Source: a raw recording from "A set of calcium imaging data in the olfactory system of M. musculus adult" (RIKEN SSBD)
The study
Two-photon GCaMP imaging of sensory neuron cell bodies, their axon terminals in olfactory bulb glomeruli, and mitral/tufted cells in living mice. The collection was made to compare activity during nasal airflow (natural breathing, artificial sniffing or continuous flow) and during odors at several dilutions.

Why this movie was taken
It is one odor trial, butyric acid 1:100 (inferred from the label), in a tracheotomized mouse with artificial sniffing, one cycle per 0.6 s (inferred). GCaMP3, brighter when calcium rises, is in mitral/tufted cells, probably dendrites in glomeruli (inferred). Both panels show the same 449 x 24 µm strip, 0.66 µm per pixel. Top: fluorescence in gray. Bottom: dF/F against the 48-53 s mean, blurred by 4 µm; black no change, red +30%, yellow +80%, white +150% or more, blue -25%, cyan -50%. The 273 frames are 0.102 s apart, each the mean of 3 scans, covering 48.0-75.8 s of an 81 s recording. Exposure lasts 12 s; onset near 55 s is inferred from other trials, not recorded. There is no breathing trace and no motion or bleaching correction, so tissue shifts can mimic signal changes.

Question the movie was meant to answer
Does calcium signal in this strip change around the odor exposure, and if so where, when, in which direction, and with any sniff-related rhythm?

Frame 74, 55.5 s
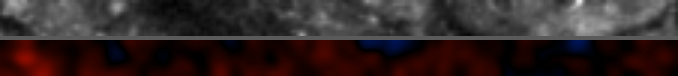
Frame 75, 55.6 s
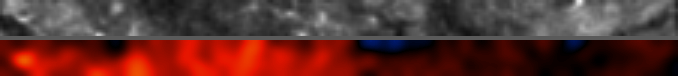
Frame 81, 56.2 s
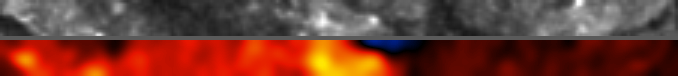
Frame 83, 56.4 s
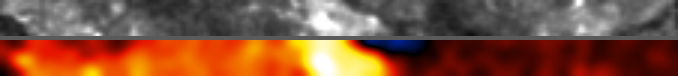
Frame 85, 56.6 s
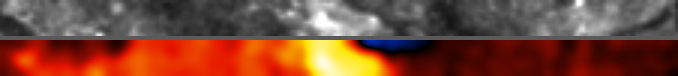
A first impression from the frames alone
One glomerular region is held down through butyric acid, then rebounds when its excited neighbour switches off. In the frames, the cluster loses its airflow upswings from about 55.5 s and stays mostly about 5-10% below baseline while the tufts beside it reach about 150%. Near 67.5-67.8 s it rises above any pre-odor level, to about 45% at 68.3 s, and then pulses for seconds as the middle tufts cross below baseline. The two regions swap sign within a few frames across a sharp border, and the notes say three other trials repeat this. Inference: the odor may block an airflow-sensitive receptor or inhibit this glomerulus laterally. The overshoot needs an extra step, such as recovery of unadapted sensory input or rebound excitability. Suppression does not deepen in step with the neighbour's sniff surges, which weakens simple graded lateral inhibition.

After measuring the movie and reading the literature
A silenced smell-map patch rebounds after odor ends
In four of four trials at one site in one mouse, a small patch of the olfactory bulb falls below its resting activity during 12 s of butyric acid while its neighbour is strongly excited, then rises above its pre-odor level when the odor stops and keeps pulsing with each artificial sniff.

The tests that would identify the cause cannot be run here: there is no sensory-terminal or glutamate recording, no receptor block, no blank or second odor, no airflow trace and one site only. What follows is a description of that site in 4 of 4 trials.

Most of the strip brightens with butyric acid. One compact cluster beside the strongest responders darkens. Before odor it pulses with each artificial sniff (about 14%, 1.67 Hz). During odor its sniff-averaged fluorescence lies below the lowest pre-odor sniff in 71 of 72 sniffs, and the pulses shrink to about 7% in mid-odor. At about 67.6 s it rises past its pre-odor maximum, peaking near +75%; all 16 first rebound sniffs and 19 of 20 late sniffs exceed the highest pre-odor sniff. Only tiles in this cluster meet the joint criterion of fall and rebound. The excited tufts meanwhile settle about 20% below baseline, with rhythm of 2-3%.

Several measurements limit the first account. Trial 2 moves 4-5 um during odor, which distorts its depth; corrected depth is -10 to -17% there and -17 to -32% elsewhere. A soma-like spot still changes by -18% after alignment in trial 2. Sniff pulses are clearly larger after odor in only 2 of 4 trials, so I do not claim enlargement.

Could processing produce it? The movies average three scans, show an excerpt of a cut strip, and are smoothed and gamma-scaled, with blur in the lower panel. A 0.1 s average cannot make a fall and overshoot lasting seconds; different black levels change size but not sign; in trial 1, 24 uncorrected rebound frames at the baseline position average +39%. The strip cuts the cluster, so whether it is a whole glomerulus is unknown, and an axial shift is not fully excluded.

Inference: odor withdraws airflow-driven excitation, which returns with overshoot. Receptor-level and lateral inhibition both remain. Slow anticorrelation with active zones in 3 of 4 trials favours lateral inhibition; its absence in trial 2 and in-phase pulsing within sniffs go against a simple version. The two regions' exchange is near-simultaneous, but causation is untested.

Nearest opened work is PMC3578271, where 4 of 7 odor-inhibited juxtaglomerular neurons rebounded above baseline. What remains new is this sequence in a presumed mitral/tufted tuft region under fixed sniffing, next to a region of opposite sign. The likely source paper was not readable and may show it. I rate this a reliable but narrow new case of a known kind.

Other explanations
1. Lateral inhibition of mitral/tufted cells by excited neighbours, 0.35, overlapping with presynaptic forms of the above. For: slow anticorrelation in 3/4 trials. Against: none in trial 2; within a sniff the regions pulse in phase (peak lag 0 to +1 frame, 4/4), with no push-pull. So the first reader's argument against graded inhibition holds within sniffs only.

2. Motion or focus, 0.04. For: trial 2 moves 4-5 um and trial 4 about 2-3 um after offset; in these and trial 5 no rebound frame sits exactly at the baseline position. Against: trial 1 has 24 such uncorrected rebound frames, mean +39%; uncorrected odor frames at baseline position give -28, -14, -22 and -25% in trials 1, 2, 4, 5. Structure is kept, r=0.96-0.97. An axial shift cannot be fully excluded.

3. Display, averaging or detector effects, 0.02. Adding or subtracting an assumed black level changes size but not sign (rebound +30 to +64%). Undershoot beside bright pixels cannot give the overshoot.

4. Pump or valve airflow change at odor end, 0.1 as a contributor. No flow trace. Tufts lose their rhythm and distant regions stay near baseline, against a global surge; a glomerulus-specific effect is open.

5. Independent OFF response, 0.1; open.

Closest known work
Nearest opened: PMC3578271 (Homma 2013). Juxtaglomerular neurons inhibited by odor resume firing after it, 4 of 7 with a rebound above pre-stimulus rate, variable between responses. Same: inhibition then overshoot in the glomerular layer. Left as new: the same sequence in a presumed mitral/tufted tuft region, with 12 s odor, imposed sniffing, 4/4 trials, and an adjoining region with opposite sign during and after odor.

PMC8059884 (opened): suppressed mitral/tufted calcium often with reduced glutamate; no evidence of widespread surround inhibition; in the passages read 'rebound' appears only in a reference title.

PMC11908152 (opened): stronger excitation goes with stronger suppression across glomeruli; no rebound passage found.

PMC6597857 (opened): sparse inhalation-linked suppression in mitral/tufted cells.

PMC3610170 (opened): apparent offset responses from sniff bursts in awake mice; here sniffing is imposed.

PMC13116878 (opened): airflow-driven basal activity by glomerulus.

PMC7335155 (opened): antagonism in sensory neurons for mixtures.

PMC6474342 (Economo 2016): tried, not in the open collection. Inagaki 2020: not retrieved.

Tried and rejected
- Phase correlation failed on a library argument; replaced by normalised cross-correlation.
- Uncorrected trial 2 trace: false mid-odor recovery.
- Within-sniff push-pull: not seen in 4/4.
- Slow anticorrelation as proof of lateral inhibition: rejected (absent in trial 2; confounded).
- 'Enlarged sniff pulses after odor', in my first draft: clear in only 2/4, withdrawn.
- Odor-onset latency order: not decisive at 0.1 s steps beside a 14% rhythm.
- Last literature search refused, limit reached, so the search is incomplete.

